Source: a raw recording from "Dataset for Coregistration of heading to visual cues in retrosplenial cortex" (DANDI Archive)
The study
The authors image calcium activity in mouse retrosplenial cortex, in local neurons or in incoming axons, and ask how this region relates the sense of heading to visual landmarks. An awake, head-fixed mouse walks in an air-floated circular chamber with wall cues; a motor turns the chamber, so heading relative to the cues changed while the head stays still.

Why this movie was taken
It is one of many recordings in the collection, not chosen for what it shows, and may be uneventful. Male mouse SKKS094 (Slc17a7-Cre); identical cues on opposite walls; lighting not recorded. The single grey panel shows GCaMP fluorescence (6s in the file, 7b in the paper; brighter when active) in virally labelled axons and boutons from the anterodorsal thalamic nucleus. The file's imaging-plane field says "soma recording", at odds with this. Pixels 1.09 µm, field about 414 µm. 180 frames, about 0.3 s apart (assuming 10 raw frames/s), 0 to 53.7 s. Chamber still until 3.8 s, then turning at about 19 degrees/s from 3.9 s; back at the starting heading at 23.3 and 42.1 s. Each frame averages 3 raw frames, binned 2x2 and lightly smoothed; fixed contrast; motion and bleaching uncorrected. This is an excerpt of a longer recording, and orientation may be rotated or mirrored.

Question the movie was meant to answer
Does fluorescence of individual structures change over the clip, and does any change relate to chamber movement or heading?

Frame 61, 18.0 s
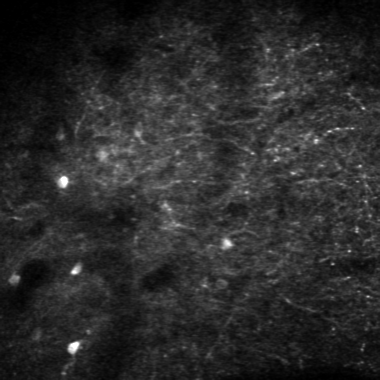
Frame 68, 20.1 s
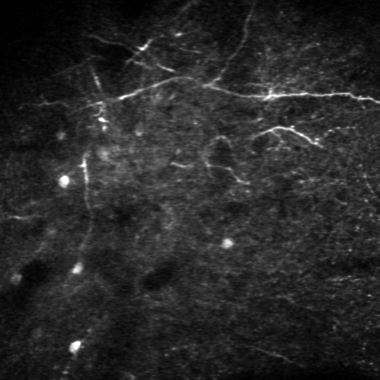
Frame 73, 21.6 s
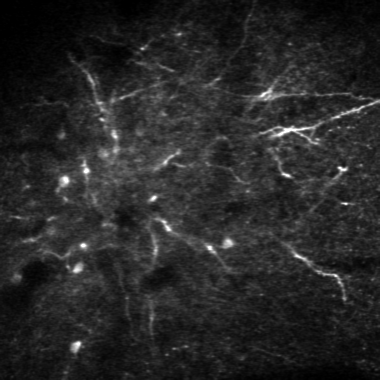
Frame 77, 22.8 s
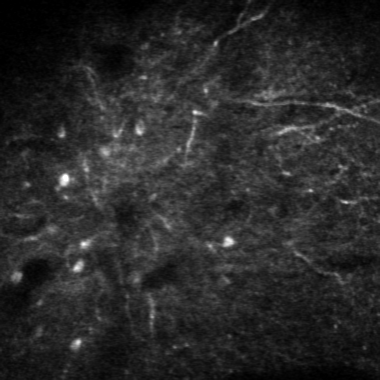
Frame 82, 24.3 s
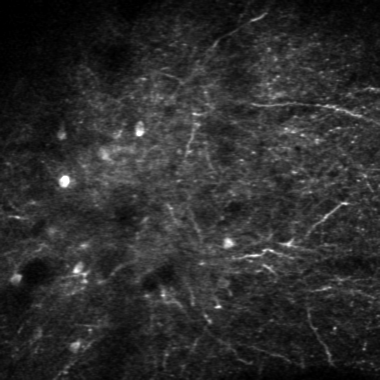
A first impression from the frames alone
A bouton row may be active over the same broad heading range on two laps. The notes list three separate onsets. In the sheets the row is visible from about 17-18 s through 19.8, 21.6, 24.3 and 25.8 s. It is visible again from 33.3-35 s through 36.6, 38.1, 41.4, 42.9 and 44.4 s, and faintly at 45.6 s. It is absent or barely visible at 6-12 s and at 48.9-51.3 s. Read as two long epochs, it spans roughly heading 245 to 50 on the first pass and 190-220 to about 65 on the next. Head-direction cells in other work have broad tuning, which at 19 degrees/s would give activity lasting several seconds, unlike the 1-3 s events in smooth processes. Two facts count against it: the row is dark at the starting heading before turning, and jolts at 41 s could help reveal it.

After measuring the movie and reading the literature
A bouton set brightens twice, one lap apart
Eight small swellings on nerve fibres in mouse cortex lit up together twice, about one turn of the chamber apart, but two flashes in one clip are too few to say that they signal which way the mouse was facing.

The deciding tests for heading tuning (many laps, both directions, light and dark, a depth control) cannot be run on this two-lap excerpt, and the weaker tests that could be run did not support it.

Thalamic head-direction neurons fire when the animal faces one way, and the source paper (PMC10082791) reports that their terminals in retrosplenial cortex show one activity peak per turn. The first reader suggested that one bouton row does this over a broad range on two laps.

The row is real. It is dark before 16 s, steps up around 17 s, fades, steps up again near 34.8 s, and is dark by about 49 s. Eight of eight sites examined, one about 160 µm away, rise within one or two frames of each other at both bursts. They were selected for alikeness, so this shows coherence, not prevalence. One branching axon or several co-active axons would do this; which one is untested. At all eight sites the bright frames exceed dark frames with matched lateral position. Neuropil subtraction leaves both bursts. The ring-shaped body does not follow the row, but depth was not measured. Averaging three raw frames blurs timing to 0.3 s and cannot create the bursts; saturation and duplicated frames were absent. The excerpt does limit the evidence to two bursts.

The description needs correcting. Each "epoch" is a burst of about 3-5 s with a dimmer tail, the second starts later than stated, and the 42 s brightening follows a large jolt.

Do the bursts signal heading? They begin at +154 and +133 degrees, 17.7 s apart against an 18.8 s lap, with a phase-randomised p of 0.04 before selection. Against this, random onsets would agree as closely 12% of the time, a circular-shift test gives 13%, and the row was chosen among 31 ensembles. Removing image shifts lowers the lap correlation to 0.17. The first burst coincides with a wider brightening: 103 of 757 spots step up then, and 37 at the second. Paired steps across the field are no more common at the lap lag than independence predicts (4.24 against 4.31), while 24.9 s shows an excess. Five other movies show no clear lap enrichment.

A response to the two identical cues is unlikely, since there is no half-lap repeat, but lighting is unknown. Thalamic origin is inferred, as somata and dendrite-like processes are labelled too.

Conclusion: a genuine synchronous bouton set in one clip, compatible with the heading-tuned axons already reported, with tuning and cause undetermined. If tuned, it is an ordinary example of the published result.

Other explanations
1. Timing near one lap by chance, or from unmeasured behaviour such as running (about 40%). For: no excess of lap-spaced steps among 757 spots, and a field-wide brightening at 17.1 s involving 103 spots; ensembles recur at about 25, 28 and 39 s; jolts at 15.6 and 32.7 s precede the two bursts by about 1.5-2 s and jolts have a weak 18 s autocorrelation, 0.19. Against: jolts at 4.5 and 22.5 s are followed by little or nothing.
2. Focus change exposing the set (about 10% for the main bursts, higher for the 42 s bump). For: lateral shift correlates 0.55 with the row; the coarse-structure match is high at 17-20 and 41-44 s (0.91), though 0.85 at 35-37 s. Against: matched-shift test at 8 of 8 sites, step onsets, distant site. Depth is unmeasured.
3. Neuropil or neighbouring-process bleed (about 5%). Neuropil correlates 0.42 and rises near 16.8 s, but is low at the second burst; annulus subtraction keeps both.
4. Visual-cue response. Identical opposite cues predict peaks about 9.4 s apart; the row's autocorrelation there is -0.35. Lighting is not recorded. About 5%.
5. Local retrosplenial rather than thalamic axon (a question of origin, compatible with the others). Somata and dendrite-like processes are visible, so origin is inferred from the record.

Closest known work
PMC10082791 (opened) is the nearest: same dataset and preparation, unimodal heading tuning of ADN terminals averaged over trials. Here there is one bouton set over two laps, without significant tuning. Nothing is left as new beyond a description of this set; its dim tail is untested.
PMC10060160 (opened, passages): mouse ADN calcium imaging in freely moving animals; head-direction cells covering all directions, with drift and gain changes. Somata, not axons. It offers a possible reason for internal heading to depart from chamber heading, not tested here.
PMC10932540 (abstract seen; a term search of the full text found no match): simultaneous ADN and retrosplenial tetrode recording, nearly synchronous head-direction signals.

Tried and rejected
- Lap recurrence across the field: none at 18.8 s in 800 spots, none above expectation in paired steps of 757 spots.
- Frame similarity in six movies: finds recurrences at about 25, 28 and 39 s in the main movie, so it can detect recurrence, but no lap stripe there.
- Half-lap cue explanation: rejected for the row.
- Lateral motion as sole cause: rejected by matched-shift comparison, 8 of 8 sites.
- (317,139) and (303,135) look like part of the chain but have different time courses and were excluded.
- (98,133) and (17,217) also step up at both times but were not followed as members; (17,217) lies close to (16,217), whose time course differs.
- Two-burst structures in two other movies: selected by timing, so not a replication.

